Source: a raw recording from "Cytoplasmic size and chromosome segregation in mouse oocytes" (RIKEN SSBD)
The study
The authors artificially halve or double the cytoplasm of mouse oocytes, film them with controls in meiosis I, and ask whether cytoplasmic volume affects the acentrosomal spindle and the chromosomes.

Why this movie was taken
It is one of many recordings made to compare oocytes of different cytoplasmic size. Whether this one is halved, doubled or control was not recorded, nor was the stage at the first frame. Left: confocal fluorescence, a maximum projection of 11 planes 4 µm apart. The archive names no markers; green (EGFP) is probably spindle microtubules and magenta (mCherry) probably chromosomes, both inferred. Right: transmitted light, middle plane only. Field 53 µm, 0.119 µm per pixel, so the whole cell may not be visible. 160 frames, about 5.17 min apart, 0 to 821.7 min; 48 are missing and black. Whole-field jumps are probably the microscope re-centring. Images are smoothed, gamma 0.8, with fixed contrast per channel, so a weak channel may show mostly background; bleaching is uncorrected. The movie was not selected for its content and may be uneventful.

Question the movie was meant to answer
How do the green and magenta signals change in shape, position and arrangement over time in this oocyte, and does it divide during the recording?

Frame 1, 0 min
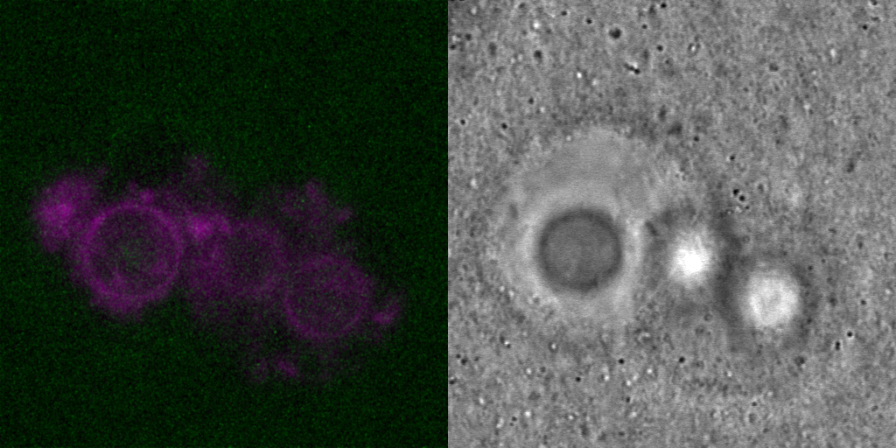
A fully grown mouse oocyte waits in prophase I with its chromosomes inside a large nucleus, the germinal vesicle. When meiosis resumes, the envelope breaks down and microtubules, organised by many small centres instead of centrosomes, gather around the chromosomes and build a bipolar spindle. The spindle normally migrates to the cortex, and the oocyte separates its homologous chromosomes while casting one set into a small polar body. The study asks whether cytoplasmic volume affects how well this works.

This oocyte is still before nuclear breakdown. In transmitted light, a smooth nucleus about 20 µm wide excludes the granular cytoplasm and holds one round, dense nucleolus. The chromatin, the presumed mCherry signal, wraps this nucleolus as a ring with brighter clumps. In other work, this surrounded-nucleolus state marks oocytes that have silenced transcription and can mature.

Chromatin also outlines two more round bodies beside it, matching bright spheres that are probably nucleoli out of focus. All the chromatin spans roughly 43 µm, wide for one nucleus, so a second nucleus at another depth is possible, perhaps from cell fusion, but this frame cannot settle it. The presumed microtubule signal is faint and diffuse, with no spindle yet.

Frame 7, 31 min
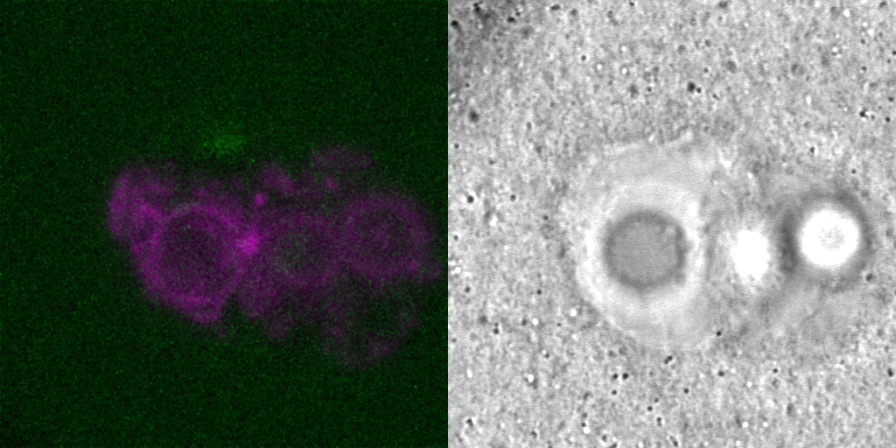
The oocyte is still in prophase, but its microtubules are probably starting to organise beside the nuclei. From about 16 min two small foci of the presumed microtubule marker stand out, one at the nuclear edge and one over the junction between the nucleoli. The junction focus weakens after 21 min, and by 31 min the edge patch, about 4 µm across, is the clearest microtubule signal in the cell. Both are probably microtubule-organising centres. In other mouse oocytes these are stretched along the envelope before breakdown and fragment further afterwards to supply spindle poles (PMC4501430).

Breakdown has not happened. The nucleus still excludes cytoplasmic granules, the nucleolus stays compact and chromatin still rings it. The nuclear outline has become uneven near the patch, perhaps because microtubules push or pull on the envelope, though a slight focus shift could also do this.

A second smooth, granule-free zone now shows around the far nucleolus, strengthening the case for two adjoining nuclei. The line of nucleoli swings by nearly 20°, so the nuclei are being turned or shifted together, probably by cytoplasmic forces.

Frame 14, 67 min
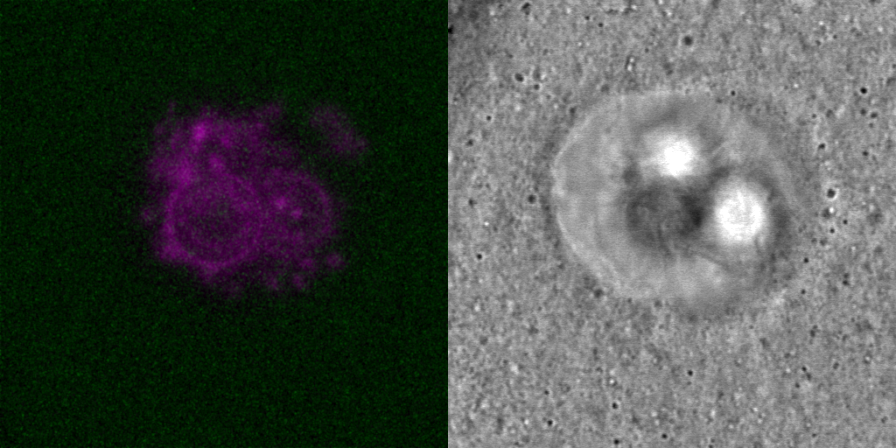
The oocyte holds two intact germinal vesicles, and they are probably rolling over each other while it remains in prophase. By 41 min, two smooth, granule-free nuclei meet at a clear cleft, one around the dense nucleolus and the other apparently holding the two bright ones. Two nuclei suggest fused oocytes, and so doubled cytoplasm, though this is not proof.

Between 57 and 62 min the pair rearranges quickly: the nucleoli converge and leave focus, and by 67 min the chromatin spans about 26 µm, down from about 37 µm at 57 min. One nucleus probably tips above or below the other, pushed by cytoplasmic forces. Nuclear fusion could also explain the single oval outline, but fine lines across it may be envelopes still pressed together.

The presumed microtubule patch at the nuclear edge fades by 41 min and is then lost, so it may have left the imaged depth or dispersed; it was not the start of sustained spindle assembly. A weaker focus between the nucleoli flickers on until about 62 min. Granules remain excluded and chromatin still rings the nucleoli, so breakdown has not begun.

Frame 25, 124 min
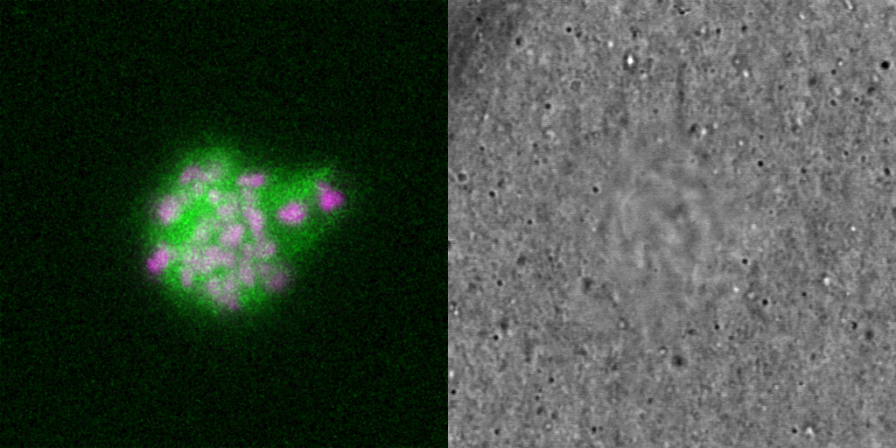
The oocyte has resumed meiosis and is merging its two chromosome sets into one microtubule mass. At 78 min the nuclei still lie side by side with a cleft between them, so the single outline at 67 min was overlap, not nuclear fusion. By 93 min both envelopes and their nucleoli are gone and granules fill the space. This near-synchronous breakdown fits a shared cytoplasm in which CDK1 activates.

Chromatin condenses quickly into two bright masses, one still curved around a hollow, probably where a nucleolus dissolved. Presumed microtubules appear first faintly between them, spread around both by 103 min, and by 124 min form a bright ball about 16 µm wide, probably nucleated by Ran-GTP near chromosomes and by dispersed organising centres. Microtubule forces probably draw the sets together and resolve the clumps into compact bodies, likely bivalents, too overlapped to count.

A tapered extension holds two outlying chromosomes, perhaps latecomers being gathered in. No bipolar axis is evident yet.

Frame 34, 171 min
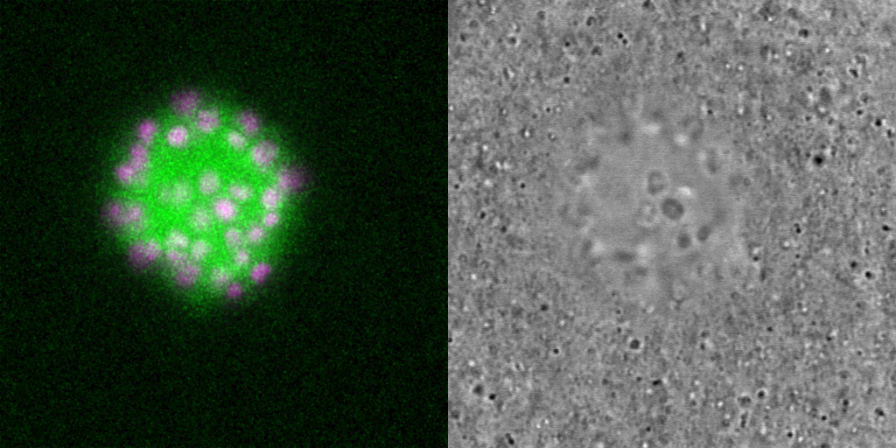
The oocyte has merged both chromosome sets into one rounded microtubule ball and is spreading the chromosomes over its surface. The tapered extension shortens by 134 min and its last outlier is drawn to the edge by about 145–155 min. The mass stays angular until then, but by 171 min it is nearly round and about 20 µm across, with a brighter presumed microtubule signal, so polymer is probably still accumulating.

The crowded chromosomes separate into compact bodies, many now at the rim and leaving gaps inside. Those over the centre may lie on the near or far surface, since projection flattens depth. In other mouse oocytes, chromosome arms are pushed outward along microtubules, partly by chromokinesins, before a belt forms; that probably applies here.

About 30 bodies can be resolved, some perhaps overlapping. A single oocyte carries only 20 bivalents, so this strongly supports two genomes and probably a fused, doubled oocyte.

The ball excludes granules and still lacks two poles; the oocyte has not divided.

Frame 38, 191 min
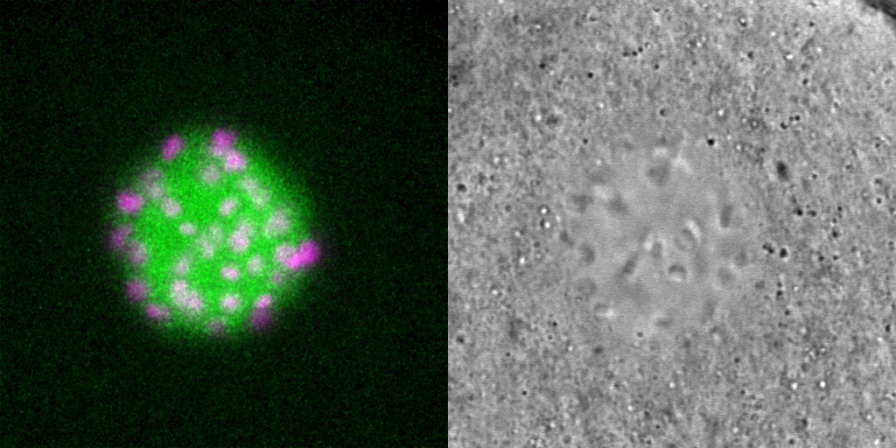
The oocyte still has a multidirectional microtubule ball with chromosomes over its surface, and has not yet set up two poles. The ball widens only from about 20 to 21 µm after 171 min and its presumed microtubule signal rises by less than a tenth, so its growth has slowed, while the chromosomes keep rearranging. Several that looked like single round bodies at 171 min become oblong or paired by 181–191 min. This could be bivalents turning side-on or being stretched as microtubules engage them, although neighbours overlapping in the projection would look similar.

Some chromosomes gather into small groups. One pair on the flank nearest the visible cell edge bulges outward from 181 min, and by 191 min the ball is flattened beside it, giving a slight corner. Uneven microtubule sorting probably causes this, but it is too small to call the first sign of an axis. Chromosomes still lie over the centre, so no belt has formed.

The oocyte margin enters the field roughly 35 µm from the ball's centre. The ball and cytoplasm shift in the field, so this does not show migration toward the cortex.

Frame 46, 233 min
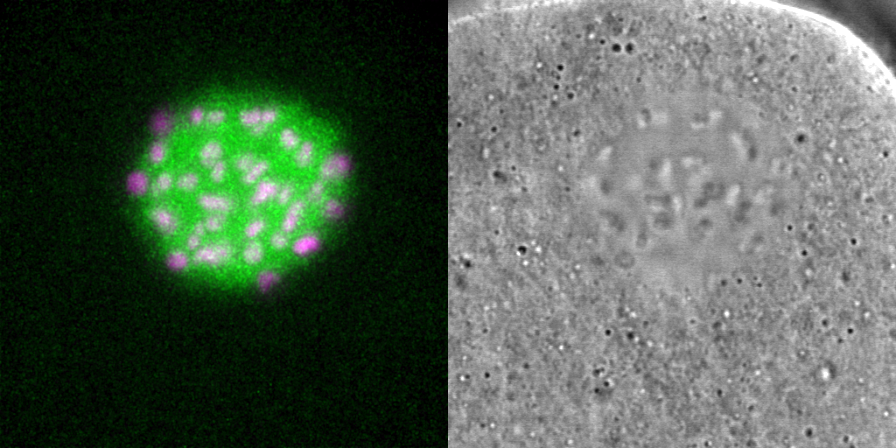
The oocyte still has no bipolar axis, about 140–155 min after nuclear breakdown, but its microtubules are probably pulling harder on the chromosomes. From 207 min more bodies look rod-like or two-lobed, and matching rods in transmitted light argue against overlap alone. They are likely bivalents stretched by opposing forces while chiasmata hold the homologues together. They point in different directions and remain over the ball's centre as well as its edge, so no belt has formed.

The ball becomes notched and oval by 217 min, about 23 by 20 µm, and is still oval, about 24 by 21 µm, at 233 min. The corner at 191 min was therefore transient, but microtubules are no longer spread quite evenly. The chromosomes are not yet ordered around this long direction, so it is at most a hint of an axis. Roughly 35 bodies are resolved, still favouring two genomes, although separated lobes could inflate the count.

The ball's centre is now roughly 24 µm from the visible oocyte margin, closer than before. This may be early drift toward the cortex, but a change in cell orientation or focal plane could also explain it.

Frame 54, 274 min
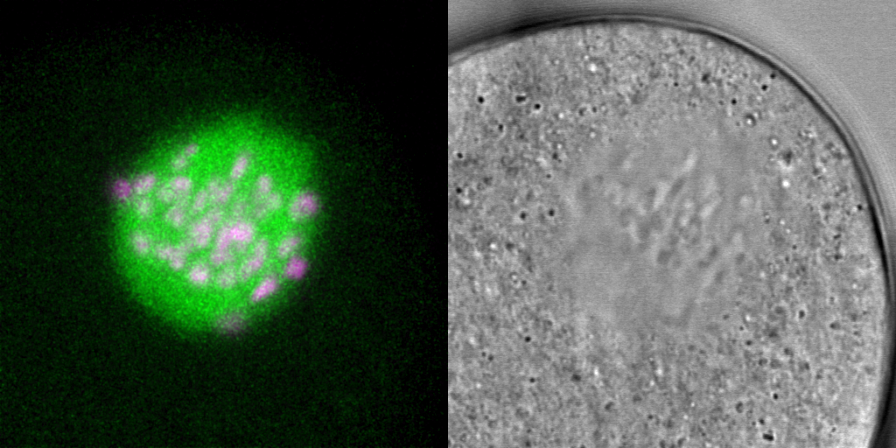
The oocyte is probably establishing its first lasting bipolar axis, about 155–180 min after nuclear breakdown. By 248 min chromosomes have left one side of the ball, exposing a cap of presumed microtubules, and this gap persists. The opposite side clears more slowly and is a second cap by 269–274 min. Between them, chromosomes form a broad band across the ball, an early, loose version of the belt.

From about 253 min many rod-like bodies lie roughly parallel, pointing from cap to cap, and transmitted light shows the same alignment. They are probably bivalents coming under opposing pulls along a shared axis, unlike the mixed directions at 233 min. In other mouse oocytes, the kinesin-5 motor KIF11 slides antiparallel microtubules apart and turns a spherical spindle bipolar (PMC12457643); that is a likely cause here. Rotation of the ball could have exposed one cap, but hardly explains both.

The ball remains broad and only slightly oval, about 25 by 21 µm, with no focused poles. Its centre is still about 23–24 µm from the oocyte margin, so any drift to the cortex is slow.

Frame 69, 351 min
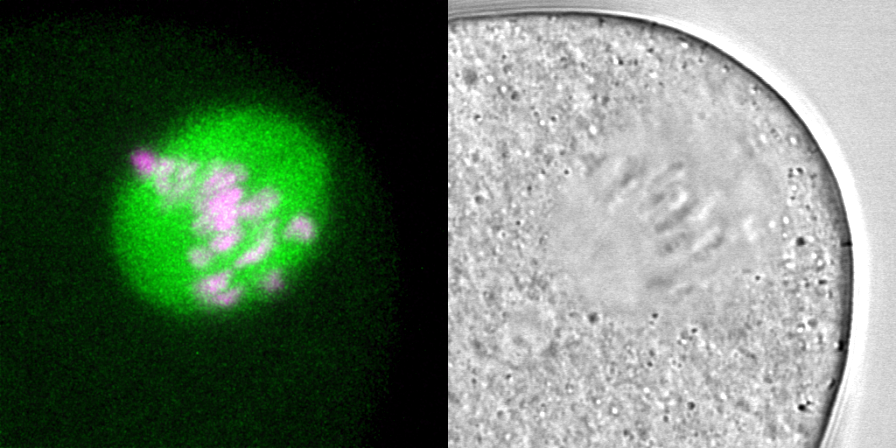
The oocyte is consolidating its bipolar axis by gathering its chromosomes toward the middle, still in prometaphase of meiosis I. At 289–300 min the rod-like bivalents lie parallel but scattered along the axis. By 310 min many have moved inward, and by 341 min most form an oblique belt, with the microtubule caps on both sides wider and clearer. Balanced pulling on paired kinetochores and chromokinesin forces along sorted microtubules probably drive this. Persistence of the axis strengthens the 274 min interpretation.

Alignment is incomplete: at 351 min one chromosome sits at the outer rim, another trails toward a cap, and one half of the belt is loose. Crowding now prevents a reliable count. The spindle remains a broad barrel-like ball about 25 µm across, perhaps slightly longer along its axis, without focused poles.

The spindle centre is now about 20 µm from the oocyte margin, suggesting renewed approach to the cortex, but a focus change at the margin makes this uncertain. Homologues have not separated.

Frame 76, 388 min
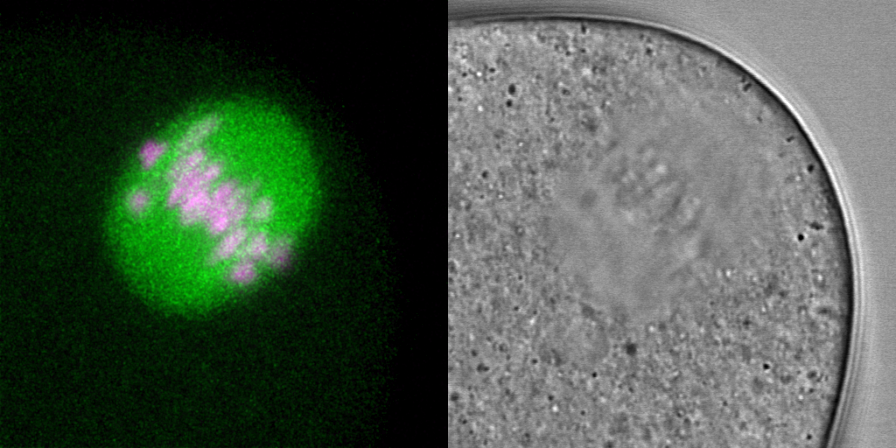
The oocyte is tightening its chromosome belt, a late-prometaphase step about five hours after nuclear breakdown. At 357 min the belt is still ragged, with a chromosome trailing toward the cortex-facing cap. By 388 min most bivalents form a narrower oblique band, many as parallel rods aimed at the two caps, and no chromosome lies isolated deep in that cap. The trailing one has probably congressed, but the gap in recording prevents tracing it. Balanced tension on paired homologues probably holds them near the equator.

The spindle is now an oval of roughly 27 by 22 µm. It is no longer than at 351 min, but about 2 µm narrower than at 305 min, so it becomes more oval by losing width, as expected if microtubules of the ball are being gathered onto one axis. Its ends remain broad.

Alignment is still incomplete: two chromosomes sit apart on one flank, one shifted toward the far cap, and others lie at the opposite rim. The spindle centre remains about 19–20 µm from the oocyte margin, so clear migration is not shown. Homologues have not separated.

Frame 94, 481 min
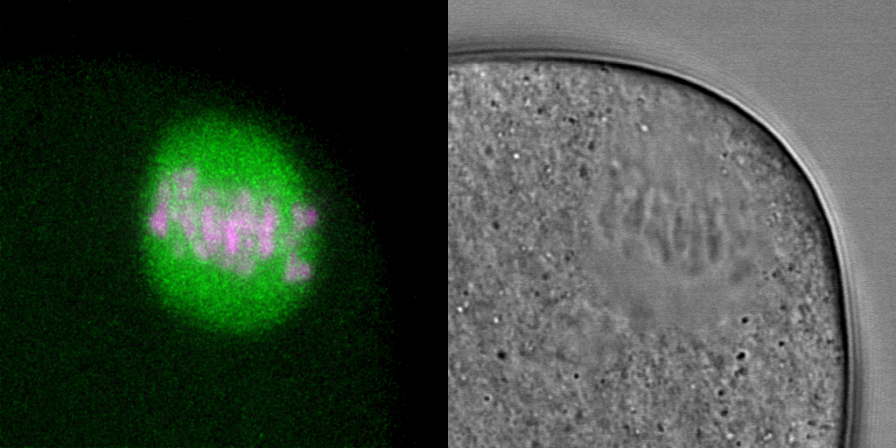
The oocyte is still in prometaphase I about 6.5 hours after nuclear breakdown, with better-aligned bivalents but no completed plate. Two chromosomes apart on the inner flank at 388 min probably congress: only one stands apart by 419 min, and by 434 min it adjoins the belt. Many bivalents lie as parallel rods about 6–7 µm long, more uniformly directed than at 388 min but not clearly longer, consistent with continued opposing pulls while chiasmata hold the homologues together.

Alignment is not stable. A chromosome stays off the belt on the opposite flank through 481 min, and at 465 min the inner end of the belt straggles toward one cap. Such bivalents may help keep the checkpoint active, but the movie cannot show that.

The spindle, still about 27 by 21 µm with broad ends, turns by roughly 30°. Its axis pointed at the nearest cortex and now lies oblique to it, so this is probably spindle rotation. Its centre is about 16 µm from the margin, suggesting slow approach, though cell turning or focus could contribute. No division has occurred.

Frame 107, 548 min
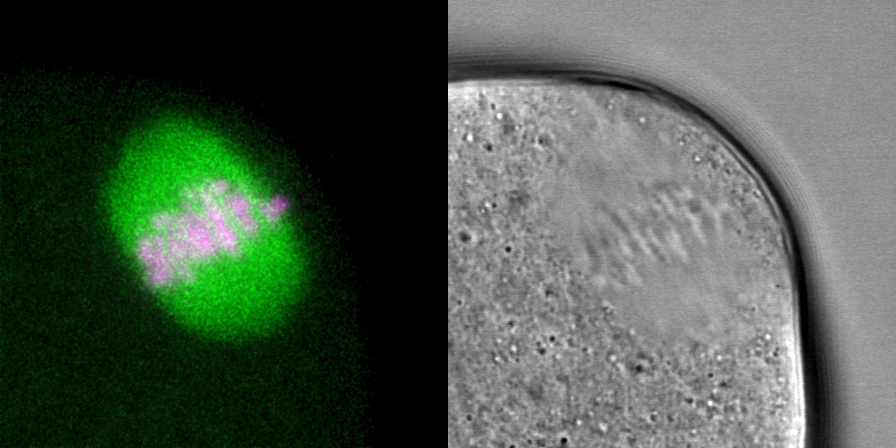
The oocyte is narrowing its spindle and holding a fuller chromosome belt, but about 7.5 hours after nuclear breakdown it has not entered anaphase. The presumed microtubule mass loses about 2 µm of width and gains only 1–2 µm of length, ending near 29 by 20 µm, and one end begins to taper. It is no longer than at 351 min, so most of its reshaping has come from loss of width. In other mouse oocytes KIF11 sliding elongates the spindle (PMC12457643), and motor-driven sorting with slow pole organisation probably acts here.

The two chromosomes apart on the cortex-facing flank remain displaced through 517 min; by 537 min only one is distinct, and at 548 min it nearly touches the belt. The other has probably congressed. The belt loosens at 537 min, when small bodies stray toward one cap, then tightens again, so alignment still fluctuates. Bivalents remain intact.

By 501 min the spindle swings roughly 60–70°, then turns partly back, leaving its long axis nearly parallel to the nearest cortex. Cytoplasmic forces probably turn it, though whole-cell rotation could contribute. Its centre is about 14 µm from the margin, but its flank, not a pole, now faces the cortex, so it is not positioned for normal polar body extrusion there.

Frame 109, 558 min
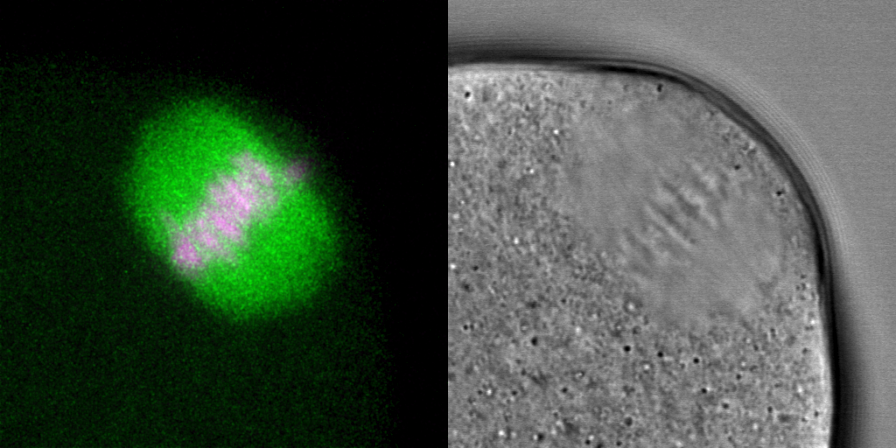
The oocyte is probably squaring its chromosome belt to the spindle axis, but remains in late prometaphase I nearly eight hours after nuclear breakdown. Over ten minutes the belt turns by roughly 15–20° and becomes straighter and slightly narrower, while the presumed microtubule mass turns only about 5–10°. The bivalents, still parallel rods in transmitted light, turn with the belt. This suggests more even pulling on the paired kinetochores rather than rotation of the spindle alone, though tilt in depth could exaggerate the difference.

The chromosome on the cortex-facing flank has not joined the belt. It stays at the spindle edge and dims by 553 min, more than its neighbours do, so it has probably shifted in depth between the widely spaced optical planes.

The spindle stays about 30 µm long and 13–14 µm from the margin, its flank still facing the cortex. No gap opens between homologues, so anaphase has not begun.

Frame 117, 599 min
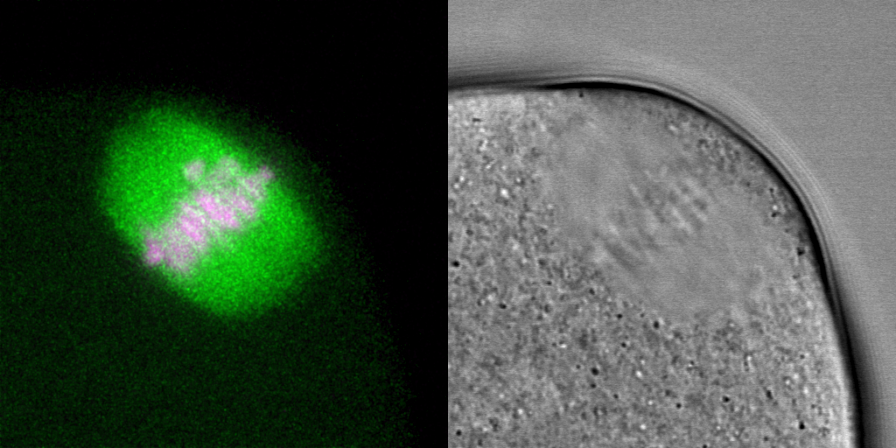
The oocyte gains one chromosome on its belt but shows another off it, so alignment is still being exchanged about 8.5 hours after nuclear breakdown. The bivalent on the cortex-facing flank brightens by 574 min and meets the end of the belt by 594 min. Its recovery supports the earlier idea that it dimmed through a shift in depth, and pulling on its kinetochores has probably brought it in.

A compact body then appears about 6 µm from the belt's midline, toward one cap, and remains there at 599 min. It was not separate at 574 min, so a bivalent has probably lost balanced attachment and been drawn poleward. Rotation in projection could also have revealed it, and the missing frames hide its path. Such instability would fit a large cytoplasm, but one cell cannot show the cause.

The other bivalents remain parallel rods, and homologues have not separated into two sets. The broad-ended spindle stays near 30 µm long and 13–14 µm from the margin, flank toward the cortex.

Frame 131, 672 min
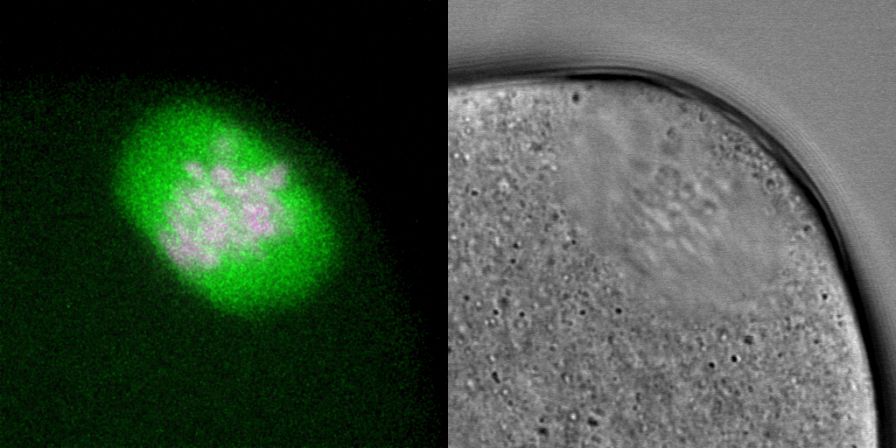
The oocyte is losing its compact chromosome belt about 9.5 hours after nuclear breakdown, without separating its homologues into two sets. At 610 min the body displaced at 599 min lies against the belt, so that excursion was brief. By 625 min one body again stands off toward the same cap. The chromosomes then spread step by step along the axis, from about 8–10 µm at 610–630 min to 11 µm by 651 min and 12–13 µm by 661–672 min, with several small bodies on that side.

Bivalents may be losing balanced attachment, or homologues may have begun an unsynchronised anaphase I. In three one-nucleus oocytes of this series, two chromosome sets with a gap between them appear within one or two frames, about 5–10 min; here the spread takes some 40 min and no gap opens, so anaphase is the weaker reading. The spindle keeps its oval outline, about 29 µm long, and transmitted light still shows rods along its axis, so strong tilt is unlikely. A tilt of about 20° is possible, however: it would make a belt 15 µm wide look up to 5 µm broader while shortening the spindle by less than 1 µm.

The spindle's flank still faces the cortex, and no polar body forms in view.

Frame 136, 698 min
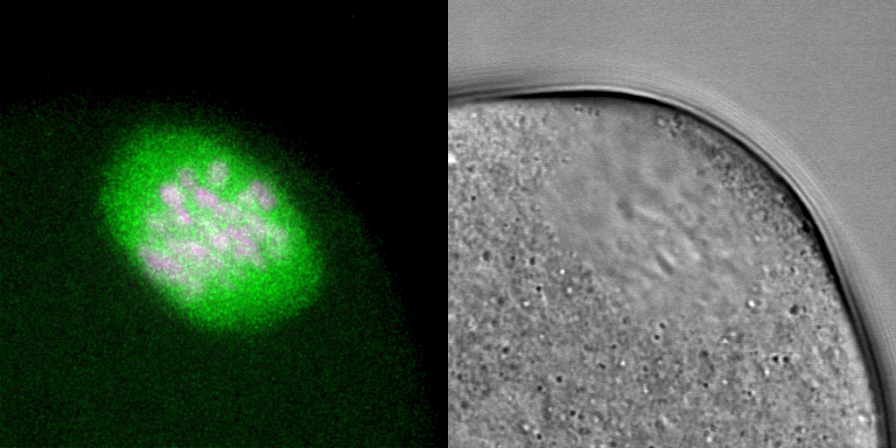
The oocyte keeps its chromosomes spread along the spindle, and is probably still stretching intact bivalents about ten hours after nuclear breakdown. From 677 to 687 min many form parallel rods aimed at the two caps, also seen in transmitted light. This weakens the idea of a belt tilted strongly toward face-on and favours axial pulling on joined homologues.

By 693–698 min gaps widen between the bodies and several lie near each edge of the band, which now spans about 14 µm, 1–2 µm more than at 672 min. An early, poorly synchronised anaphase remains possible. However, anaphase in other oocytes of this series opens a clear gap between two sets within about 10 min, and here bodies still bridge the middle. One body on the cortex-facing flank stays apart toward the same cap throughout, so it has not congressed.

The spindle remains about 29 µm long. Its centre is about 13–14 µm from the margin, so its flank lies only some 4 µm beneath the nearest cortex. No furrow or polar body forms in view.

